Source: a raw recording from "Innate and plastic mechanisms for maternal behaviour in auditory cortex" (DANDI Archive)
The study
Mouse pups away from the nest emit ultrasonic distress calls, and virgin females can learn to retrieve them while co-housed with a mother and litter. The authors imaged calcium in excitatory or inhibitory neurons of female auditory cortex during tones, pup calls and calls morphed in tempo, to ask how call sensitivity arises and what experience and oxytocin do to it.

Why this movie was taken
It is one of many recordings following co-housed virgins, tested for retrieval every 12 h, at baseline, before and at first retrieval. This is mouse NV115 (C57BL/6), 48 h before she first retrieved. Two-photon imaging, in vivo, of a calcium indicator (type not recorded) in excitatory neurons; grey brightens as calcium rises with firing. Pup calls with changed inter-syllable intervals were played; sound times are not stored. The session name contains '61f' and '500ms'; their exact meaning here is unsure. One panel, 232 frames at about 3.9 per s (59.14 s), from raw frames 425-658 of 820. Three-frame running mean (0.8 s), slight smoothing, fixed contrast, gamma 0.7. No motion or bleaching correction, so shifts in position or focus can change brightness. No scale. Not selected for content; may be uneventful.

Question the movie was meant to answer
Do excitatory neurons in this field change their calcium signal while tempo-morphed calls are played, and if so which ones and when?

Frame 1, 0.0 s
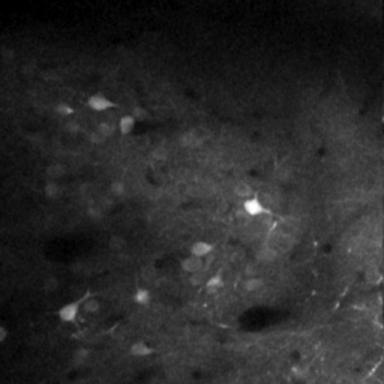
This is a patch of auditory cortex in a virgin female still 48 h from her first retrieval, where excitatory neurons receive sound-driven input from the thalamus and from each other. When one fires, voltage-gated channels admit calcium, the indicator brightens within a fraction of a second, and the signal decays more slowly as calcium is pumped out, so it reports bursts of firing better than single spikes. Pup calls with altered syllable intervals will test which cells respond, and whether they do so reliably.

About a dozen somata stand out, some with tapering dendrites, as expected of pyramidal cells. Several dimmer ones are rings, because indicator is kept out of the nucleus. Faint neuropil, the mesh of dendrites and axons, fills the space between, and thin bright processes gather at one side, perhaps because the plane tilts through different depths. Large dark gaps are probably blood vessels, which absorb light and contain no indicator.

One neuron is far brighter than the rest, filled through its nucleus and into its dendrites. A single frame cannot separate firing from heavy indicator expression, and filled nuclei often mark overexpressing cells with muted calcium responses. This frame is therefore a reference, not proof of silence or activity; only changes from it will count.

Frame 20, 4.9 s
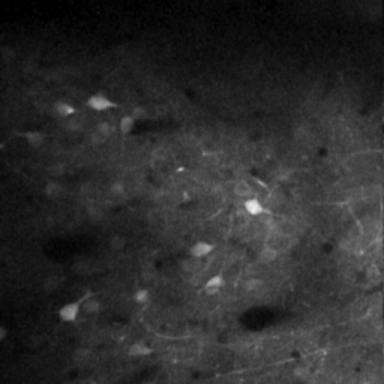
Excitatory neurons and their processes light up one after another in these five seconds, with no shared response among the cell bodies. In the distant group, a tapering neuron brightens by about half between 1.0 and 2.3 s and a smaller soma beside it rises by about the same from 1.5 to 2.8 s; both then dim in place, as calcium does when it is pumped out. Thin processes take turns too: those gathered at one side fade by about 2.6 s, a short segment shows beside the brightest neuron and then another above it, and a branched process and long fibres emerge from 3.3 s. A slip in focus could swap thin processes, but the vessel gaps and the dim, unresponsive somata hold their place and vary by only about a tenth. Most of the flashing is therefore probably calcium in separate dendrites and axons.

One pyramidal-shaped neuron in the central cluster brightens by nearly half between 4.1 and 4.9 s, with little change in its neighbours. That looks like the start of a firing burst, with its decay still to come. The brightest neuron loses about a fifth of its signal and part of its visible dendrite, perhaps as calcium from earlier firing is cleared.

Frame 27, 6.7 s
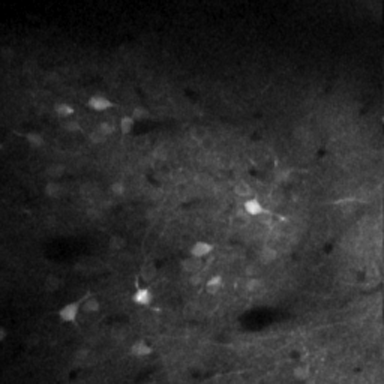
One neuron fires strongly while two others finish smaller transients. A neuron apart from the central cluster, dim at 4.9 s, begins to brighten near 5.6 s and has more than doubled by 6.7 s. A burst lets calcium into soma and dendrites together, and two processes come up from this soma as it rises. The plane reaching the cell's middle could look similar, but vessel gaps and the dim somata nearby keep their shape and brightness, so calcium is the better explanation. Its decay has not yet been seen.

In the central cluster, the pyramidal-shaped neuron that rose by 4.9 s loses half of that gain by 6.1 s without moving, which is the fall expected when calcium is pumped out and makes its rise a likely firing burst. A soma above the brightest neuron also lights up, from about 4.4 s to a peak near 5.4 s, with a process extending from it, and is already fading at 6.7 s. These three neurons take turns within about two seconds. The long fibres and branched process seen earlier fade over the same time, and most other somata hold steady, so no population-wide response is evident.

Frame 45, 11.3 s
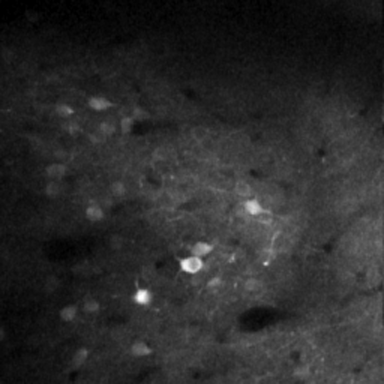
One excitatory neuron in the central cluster now fires a strong burst, rising about fourfold. Its soma, a dim outline through 9.0 s apart from a small bump near 8 s, brightens in two steps, by 10.0 s and again by 11.3 s. The brightness is a ring around a darker nucleus, with short processes showing, as when repeated spikes let calcium into the cytoplasm. The neuron touching it gains only about a tenth, so a shift in focus explains this poorly. Its decay is still to come.

Other neurons fire at their own times. The second-brightest neuron peaks near 8.7 s at about three times its starting level and then declines slowly as its two processes fade. A round soma beside the vessel gap on the far side of the central pair triples between 7.4 and 8.4 s and loses half of that gain over about three seconds. An elongated soma at the field's edge doubles by 9.0 s and half-decays by 10.5 s. The fast rises and slower falls are typical of calcium transients.

The staggered peaks argue against one synchronous population response, and without sound times none can be tied to a call.

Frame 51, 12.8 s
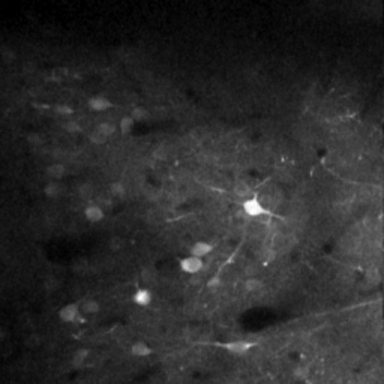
As one neuron clears its calcium, the brightest neuron begins a burst. From about 12.1 s its soma climbs by roughly half, toward the limit of the display, and its dendrites sharpen by 12.8 s. It had been dimming slowly for twelve seconds, so the abrupt rise is better explained by calcium entering during spikes than by its heavy indicator load, and it shows that a filled nucleus does not mean a silent cell.

The lower neuron of the central pair peaks near 11.5 s and then loses more than a quarter of its signal by 12.8 s. Its ring of cytoplasm dims in place until it nearly matches its nucleus, while the neuron touching it holds steady, as expected when calcium is pumped out after a burst.

Beyond the large vessel gap a spindle-shaped soma nearly doubles from 12.3 s as its tapering processes and a long oblique fibre light up. Fibres in distant neuropil join in. Several cells and processes are thus recruited within about half a second, while the second-brightest neuron simply continues its slow decline. The static vessel gaps and dim somata do not change, so this looks like shared activity rather than movement. What triggered it is not known.

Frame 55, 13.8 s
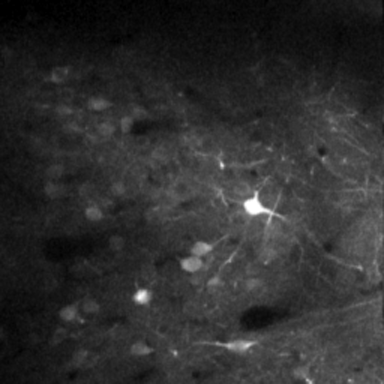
A brief, widespread surge of calcium runs through the dendrites and axons of this cortical patch. From 13.0 s about two dozen separate segments switch on within a second: a straight process crossing the brightest neuron's dendrite, branched segments beside and above that cell, and fibres in distant neuropil. Even the diffuse neuropil brightens by roughly a tenth. Movement in depth could exchange thin processes, but it should also blur or dim the unresponsive somata, and these keep their brightness and outline while the field shifts sideways hardly at all. Many inputs and dendrites becoming active together is the likelier cause, whether from a sound or a change in arousal. The crossing alone does not show that the two cells are connected.

The brightest neuron takes part: its soma now saturates the display and its dendrites stand out. A thin process running from the upper neuron of the central pair brightens with it, while that neuron's own soma stays level. The spindle-shaped neuron peaks near 13.3 s and starts to fall.

The lower neuron of the central pair keeps dimming as its calcium is cleared, and the second-brightest neuron holds on its slow decline. The surge is therefore in the neuropil and a few cells, not in most somata.

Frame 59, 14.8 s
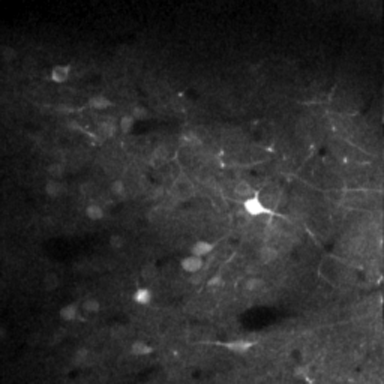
One excitatory neuron far from the central cluster fires as the neuropil surge ebbs. Its faint ring begins to brighten near 13.3 s and is about three times its resting level by 14.8 s, with the cytoplasm outshining a still-dark nucleus, as when spikes let calcium into the cell body. The somata nearest it change much less. Dendrite segments near those neighbours light up at the same time, which probably reflects local activity, since the neighbours themselves neither sharpen nor dim. Its decay is still to come.

Elsewhere the processes that came on together reach their peak near 14.1 s and fade. The straight process crossing the brightest neuron's dendrite has lost most of its signal by 14.8 s, and a branched dendrite lights up between the brightest neuron and the candidate's group. A rise and fall of about a second in many separate segments suits a brief volley of synaptic or dendritic activity.

The lower neuron of the central pair, the spindle-shaped neuron and the second-brightest neuron all keep falling gradually, as cells do while clearing calcium after firing. The brightest neuron remains saturated, so changes in its soma cannot be followed here.

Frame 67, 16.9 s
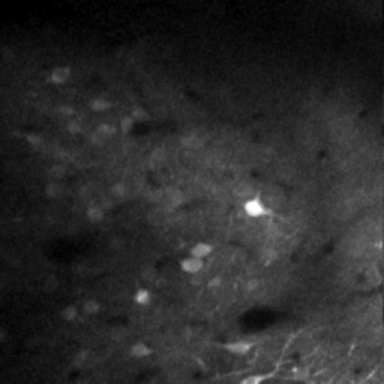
A neuron at the field's edge, beyond the large vessel gap, fires together with its dendrites. From 15.4 s its soma triples by 16.6 s as a thick, branching dendrite lights up along with it, which is what a burst carrying calcium from the cell body into its branches should do. Other fine fibres nearby brighten as well.

The distant neuron that peaked at 14.8 s loses half its gain by 16.4 s in place, so its rise now has the fast onset and slower fall of a calcium transient. The fading of the ring outline probably reflects the loss of cytoplasmic signal against a nucleus that changes more slowly.

In the central cluster, the lower neuron turns upward again from about 15.1 s, gains a third by 15.9 s and falls back by 16.9 s, while its touching neighbour changes little. A second, smaller burst on top of the first one's decay is likely.

The fine processes around the brightest neuron fade between 15.1 and 15.9 s as the neuropil surge ends. The cortex begins to slip sideways only after about 16.5 s, so just the last falls, including a drop in the second-brightest neuron, may be exaggerated by movement. No population-wide response is evident.

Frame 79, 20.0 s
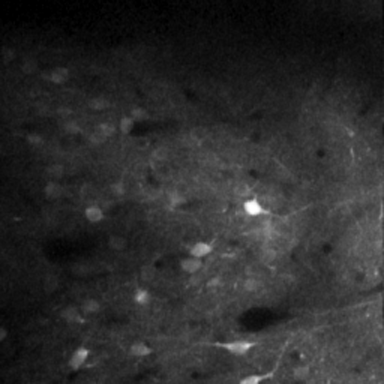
The cortex makes one real, brief movement here, and firing resumes around it. Near 17.4 s the tissue jerks sideways and settles within a second, as when the mouse moves. The second-brightest neuron falls sharply with the jerk and stays low, and two dim somata keep slightly altered levels, so a small lasting change of depth may have occurred.

The lower neuron of the central pair dims in place to about 18.4 s and then stays low. Some of that fall coincides with the jerk, but the touching neuron rises slightly instead of falling, so clearance of calcium after its second burst still fits best.

The elongated soma at the field's edge, on the far side of the brightest neuron, begins to rise at 17.6 s, after the jerk, and more than triples by 18.9 s while its nearest neighbour changes little. It dims only slightly by 20.0 s. This cell has risen before, at 9.0 s, and a second burst is likely.

From about 19.5 s two more neurons begin to climb together: the round soma that fired at 8.4 s and the spindle-shaped neuron, with its processes and a long fibre near the vessel gap. No shared response of most somata is visible.

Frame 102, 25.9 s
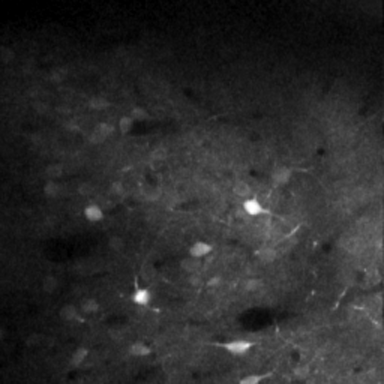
Several excitatory neurons fire in turn over these six seconds. The spindle-shaped neuron more than doubles by 21.2-21.8 s, saturating in part, then falls over several seconds to half its gain by about 25.6 s, with its tapering dendrite following. The round soma that fired at 8.4 s rises in two steps, at 20.5 s and to 23.8 s, when it reaches more than three times its resting level. Its even filling then suggests that calcium has equalised between cytoplasm and nucleus. The edge neuron with the thick dendrite peaks again near 22.3 s, and the elongated edge soma decays to half by 22.0 s, completing its transient.

The second-brightest neuron, still falling until about 22.8 s, then more than doubles by 25 s as its own two processes return. They came up with the soma in its first burst too, so they are probably its dendrites filling with calcium. A soma above the brightest neuron rises at 23-23.6 s and holds.

The straight process crossing the brightest neuron's dendrite lights up again, at 22.0-23.8 s, along exactly its earlier path. The brightest neuron gains a little at 23.6 s. Vessel gaps and dim somata stay fixed, so revisiting a depth explains this poorly. The cells remain staggered, without a population-wide response.

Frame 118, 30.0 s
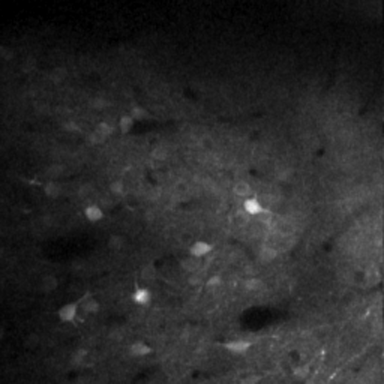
Activity in the field wanes to its lowest level while one neuron starts a new burst. This cell, one of two touching somata on the far side of the second-brightest neuron from the large vessel gap, is faint at 26.6 s, starts rising near 27 s and reaches three times its level by 28.7 s, with several dendrites showing. The cortex does slip sideways briefly at 26.5-27.2 s, but it has settled by the time most of the rise takes place, and the touching neighbour stays level, so calcium entering soma and dendrites is the likely cause. It dims only slightly by 30.0 s, which suggests continued firing or slow clearance.

Other neurons clear calcium. The spindle-shaped neuron falls steadily and its processes shorten with it, the round soma declines after a small rise near 27.6 s, and the soma above the brightest neuron fades. The brightest neuron loses nearly a fifth. The second-brightest neuron dips at 26.9 s and recovers at once, a change that belongs to the movement, then declines gradually.

The straight process by the brightest neuron has gone dark, and a few long fibres beyond the vessel gap light from 28.7 s. By 30 s fewer processes are active than at any earlier moment. No shared population response appears.

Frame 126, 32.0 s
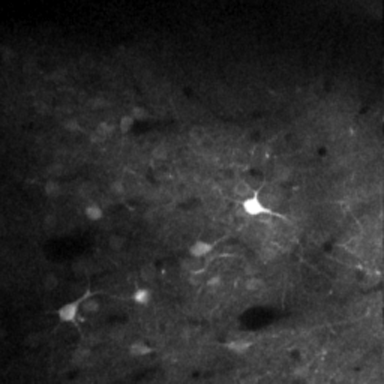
The quiet ends as the brightest neuron and another cell fire almost together. Until about 31 s few somata or processes are active and the field is at its dimmest. Then the brightest neuron climbs by a third within a second until it saturates, and its dendrites lengthen and branch into view, as when a burst carries calcium into them. The neuron that brightened near 28 s nearly doubles between 30.5 and 32.0 s, its dendrites showing farther out, while its touching neighbour does not change.

A curved process beside the central pair, thin branches near the field's edge and small bright puncta light up within the same second, and a thin process next to the upper central neuron follows the brightest neuron's dendrites. No lateral movement accompanies this, and vessel gaps and dim somata keep their shape, so a jump to another depth is a poor explanation. A shared input, from a sound or from other cortical cells, could recruit these cells and fibres together, but sound times are missing.

One process of the second neuron runs toward the second-brightest cell, which by itself does not show a synapse. The second-brightest and spindle-shaped neurons keep declining, so this is not a population-wide response.

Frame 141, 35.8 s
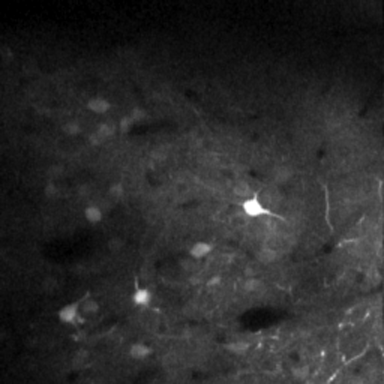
The brightest neuron's burst reaches its dendrites' peak and fades, and then the second-brightest neuron fires. The brightest soma stays saturated, but its finer branches peak near 33.0 s and then dim. A kinked process farther out, in line with one of its dendrites, and the thin process next to the upper central neuron rise and fall in step with them while the upper soma holds level. Both may therefore be branches of the brightest neuron. The neuron of the touching pair also peaks, at 32.8 s, and begins to decline.

The second-brightest soma is modest at 33.3 s and nearly doubles by 35.3 s, with its two processes brightening together as they did in its earlier rises. Calcium entering during firing is the likely cause. Its sharp drop by 35.8 s is not a decay, because the cortex slips sideways at that moment.

The curved process beside the central pair has lost half its signal by 33.0 s, after only about a second and a half. From about 35.3 s beaded fibres, perhaps axons with boutons, light up beyond the large vessel gap, a single wavy fibre appears nearer the edge, and a distant tapering soma starts to rise. No shared population response is visible.

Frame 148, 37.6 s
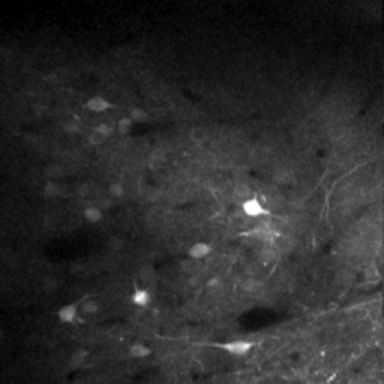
The spindle-shaped neuron starts a new burst. It is at its resting level until 36.4 s, then more than doubles by 37.6 s as a long, tapering dendrite brightens from one end. This is the third time that soma and dendrite have risen together, after 12.3-13.3 s and 19.5-21.8 s, so calcium spreading into the cell's own dendrite is the likely explanation.

Fibres beyond the large vessel gap take turns. The beaded ones peak at 36.4 s and lose half their signal by about 37.9 s, a transient of some two and a half seconds, as a long oblique fibre begins to light. Fine branches appear below the brightest neuron, and the wavy fibre nearer the edge is joined by a forked one. These are probably separate axons and dendrites active in sequence. The cortex wobbles slightly sideways through this interval, so some small changes may be movement, but dim somata and vessel gaps keep their contrast.

The distant tapering soma more than doubles from its resting level to a peak at 36.6 s. The second-brightest neuron recovers from its dip at 36.1 s as the tissue resettles and stays bright. Most other somata change little, so no population-wide response appears.

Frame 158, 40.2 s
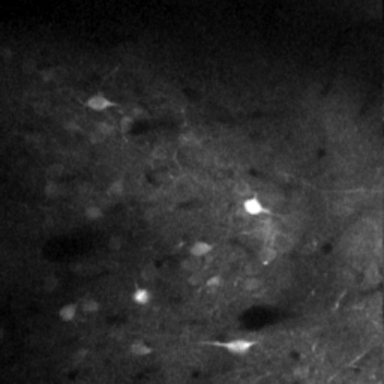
The spindle-shaped neuron completes its rise and starts to clear calcium. It peaks near 38.4 s at more than three times its resting level and has lost about a fifth by 40.2 s, as its long dendrite shortens from the tip. A thick soma would hold its brightness through a small slip in focus, so this gradual fall suits calcium clearance or weakening firing.

The long oblique fibre beyond the large vessel gap and its branches are brightest at 38.7 s and fall to half by 40.2 s, while the forked process nearer the edge fades and a straight fibre shows there instead. By 39.4 s a curved, branched process lights in distant neuropil and then weakens, and the processes below the brightest neuron fade. The fixed vessel gaps and dim somata make sequential activity in separate fibres more likely than a change of depth.

The touching-pair neuron that burst at 28-33 s continues its decline and its dendrites go dark with its soma, as expected when calcium is cleared. The second-brightest neuron also declines slowly. The distant tapering soma brightens again from 38.9 s, by about half by 40.2 s, with its dendrite showing, probably a new burst. No population-wide response is visible.

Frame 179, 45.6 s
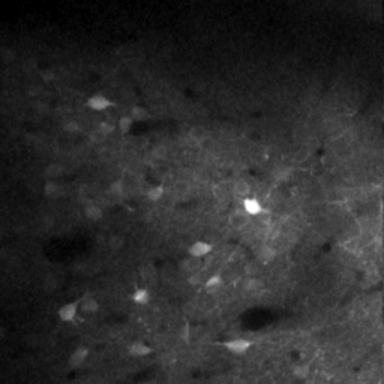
Several neurons fire modest, separate bursts while the spindle-shaped and second-brightest neurons clear calcium. In the central cluster, the pyramidal-shaped neuron that fired at 4.9 s rises again from 41.2 s, in two steps, and is almost half brighter by 43.5 s. A dim soma between the brightest neuron and the large vessel gap makes a small, brief transient: it gains about a third by 42.2 s, with its outline and an upward dendrite showing, and is nearly back by 43 s. The distant tapering soma peaks at 41.2 s and then declines.

Fibres flash around them. A wavy process in line with the brightest neuron's dendrite lights for only about a second and a half around 42.2 s, and a straight fibre and beaded fibres, perhaps axons with boutons, show beyond the large vessel gap at 41-42 s and fade by 43.8 s.

The touching-pair neuron nearly doubles between 43.8 and 45.6 s with several dendrites, while its neighbour stays level, a likely second burst. By 45.6 s the elongated edge soma and the soma above the brightest neuron are also rising.

The spindle-shaped neuron returns slowly toward its resting level, and the second-brightest neuron dims in place until 43.8 s. The central pair varies little, and no population-wide response is evident.

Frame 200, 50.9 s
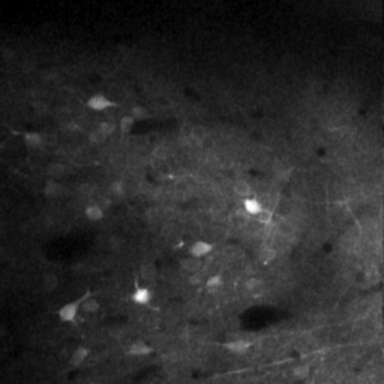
Four separate somata rise within about two seconds, the closest these cell bodies come to firing together. The round soma beside the vessel gap on the far side of the central pair nearly doubles from 48.1 to 49.2 s and loses half of that by 50.9 s. The elongated soma at the field's edge does the same in step, peaking at 49.2 s. The touching-pair neuron gains about half from 47.4 to 48.9 s, and the distant tapering soma rises to 48.1 s. All have fired before and their dim neighbours barely change, so calcium entering during spikes is likely. A brief sideways slip near 47 s comes first, which hints that movement or arousal could be the common cause, but a sound could be too.

The second-brightest neuron rises by 46.6 s with its two processes and stays high for over four seconds, as in sustained firing. The soma above the brightest neuron peaks at 46.3 s and decays.

Beaded fibres beyond the large vessel gap peak at 48.4 s and fade within about a second. The wavy fibre nearer the edge lights again at 48.1 s on its earlier path, and the straight process crossing the brightest neuron's dendrite returns by 50.9 s on its own. Most somata still take no part.

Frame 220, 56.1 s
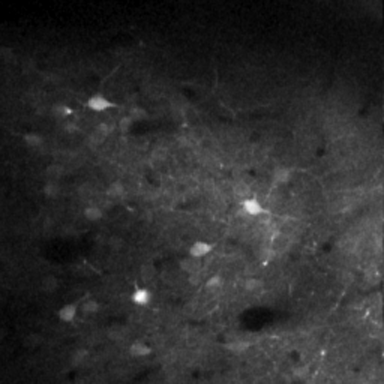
Two neighbouring neurons in the distant group fire, one after the other, late in this interval. The tapering soma climbs from about 53 s by some four fifths to 54.8 s, and the small soma beside it more than doubles from 54.8 to 56.1 s. A sideways slip of the tissue falls at 54.5-55.3 s, but the rises differ in timing and the dim somata around them stay level, so calcium is the likelier cause.

The round soma that brightened at 49.2 s keeps dimming in place to about 52.7 s and then stays low, completing its transient, while the upper neuron of the central pair barely changes. The touching-pair neuron declines by a third after 51.2 s beside a steady neighbour. The brightest neuron loses about a fifth by 55 s. These slow falls fit calcium clearance.

The second-brightest neuron gains a fifth by 52.0 s and then falls, partly during the slip. The soma above the brightest neuron rises with its arching processes to 52.2 s, weakens, and climbs again from 55.8 s, a repeated burst pattern.

The long oblique fibres fade between 51.7 and 53.5 s, and by 56.1 s puncta and short fragments, perhaps boutons, brighten across the neuropil. Without sound times, none of this can be called a response to a pup call.

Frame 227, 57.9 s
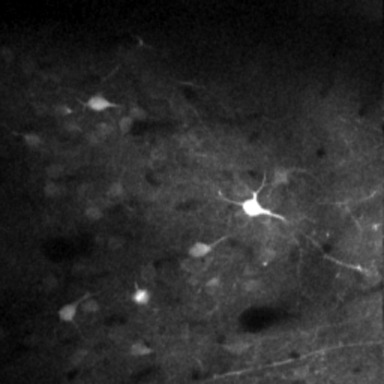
The brightest neuron fires another large burst within a second widespread brightening of the neuropil. Its soma rises from about 55.8 s by nearly half until it saturates near 57.0 s, and three dendrites sharpen by 57.3 s and hold to 57.9 s, as when spikes drive calcium into the branches. Saturation hides any further rise or decay of the soma.

The same constellation appeared in its burst at 32-33 s: the kinked process toward the field's edge and the thin process next to the upper central neuron again brighten with its dendrites, and the curved process lights again on its earlier path. The upper central soma itself hardly changes, so that thin process is probably a branch of the brightest neuron passing by. This repetition, with vessel gaps and dim somata unchanged, favours activity over a change of depth.

The neuropil brightens to a peak near 56.6 s, about a seventh above its level three seconds earlier, then falls back, as the puncta beyond the large vessel gap fade and a long oblique fibre lights. The soma above the brightest neuron peaks at 56.8 s and the touching-pair neuron at 57.1 s, while the second-brightest neuron declines. Several cells and many fibres thus share the episode, but most dim somata do not.

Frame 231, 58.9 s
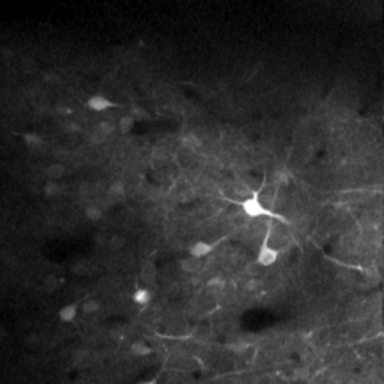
A pyramidal-shaped neuron between the brightest cell and the large vessel gap fires the strongest burst of this second. Its soma, a faint patch at 57.9 s, gains an outline and a dendrite by 58.4 s and by 58.9 s is more than twice as bright, a ring of cytoplasm around a darker nucleus. Spikes let calcium into the cytoplasm and thick dendrite first, and the neighbouring somata change little. This is the cell that made a small transient at 42.2 s.

The tissue shifts only slightly sideways, and vessel gaps and dim somata keep their shape, so better focus is an unlikely cause. Curved and branched processes light up at the same time in distant neuropil and beyond the vessel gap as the long oblique fibre fades, and the whole neuropil brightens again. The burst therefore belongs to a wider episode of activity.

Its thick dendrite runs past the brightest neuron's dendrite, close to the straight crossing process seen earlier but at a slightly different angle. That process was bright at 13.8, 22.8 and 50.9 s while this soma stayed dim, so it probably belongs to another cell.

With the movie about to end, no decay can confirm the burst, and none of the transients can be tied to a pup call.

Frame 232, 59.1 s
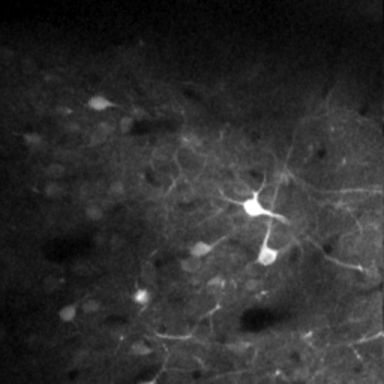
The pyramidal-shaped neuron is still brightening as the movie ends, so its burst is caught on the way up. In this last quarter second its soma gains about another quarter, to more than three times its resting level, and its nucleus looks less dark, while neighbouring somata hold steady and the brightest neuron stays saturated. Fine branches brighten too, in the neuropil beyond the brightest neuron and near the vessel gap, and the neuropil as a whole is at one of its highest levels. With vessel gaps and dim somata unmoved, calcium rising in many processes is more likely than tissue settling at a new depth; the averaging blurs the exact onset.

The neuron's thick dendrite continues on both sides of the brightest neuron's dendrite, toward a small knot of branches close to the soma that lit up at 56.8 s. It is probably this cell's apical dendrite, filling with calcium along with the soma. Its passing the brightest neuron's dendrite does not show a synapse.

Most somata do not join in, so no population-wide response of cell bodies appears. Sound times would be needed to decide whether any neuron here responds to the calls.

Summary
Sound-driven input reaches these excitatory neurons from thalamus and cortex. Bursts of spikes open calcium channels, brightening the indicator until calcium is cleared. Over 59 s the cells fired in a staggered way, with rises of about a second and falls of several. The lower central neuron rose fourfold by 11.5 s, again by 15.9 s, and cleared by about 18.4 s. The spindle-shaped neuron burst at 12.3-13.3, 19.5-21.8 and 36.4-38.4 s, the round soma at 8.4, 23.8 and 49.2 s, and the second-brightest neuron by 8.7, 25, 35.3 and 46.6 s. The brightest neuron surged from 12.1, 31 and 55.8 s. A pyramidal neuron rose more than threefold from 57.9 s and was still rising at the end.

Vessel gaps and dim somata keep their shape and brightness to about a tenth, so depth movement explains little of this. Brief sideways slips occurred near 17.4, 26.9, 36, 47 and 55 s; falls at those moments need caution, and a small lasting focus change at 17 s is possible.

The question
Yes, in part. At least ten neurons clearly change their calcium signal, most of them more than once, at the times above. Many dim somata do not. Cell bodies never respond as a population, though four rise within two seconds at 47-49 s. Dendrites, axons and diffuse neuropil surge together at 13-14 s, near 56.6 s and from 58.5 s. Sparse, cell-specific activity is usual in awake auditory cortex: in rats, sounds strongly drive under 5% of neurons at any instant [PMC2214813].

Without sound times, the movie cannot show that calls caused any change, or that tempo mattered. One recording cannot show an effect of experience or oxytocin.

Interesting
1. A straight process crossing the brightest neuron's dendrite lights at 14.1, 22.8 and 50.9 s on one fixed path, each time with the nearby pyramidal soma dim. The pyramidal neuron's own dendrite runs beside it at a different angle. In another recording of this field, each also brightens without the other. It is probably a dendrite of a cell outside the plane. Confidence is moderate; a depth stack would test it.

2. The brightest neuron has a filled nucleus but still shows repeated large rises. A kinked outer process, and one that looks like the upper central neuron's dendrite, follow its dendrites closely here and in that other recording, while the upper soma stays level. Both are probably its branches. Confidence is moderate; filling this one cell with dye would test it.

3. About two dozen processes switch on within a second at 13 s with almost no movement and dim somata unchanged. A shared input, perhaps a sound or arousal, may drive them. Confidence is moderate for shared activity, low for its cause. Traces aligned to sounds and to the mouse's movements would separate the two.

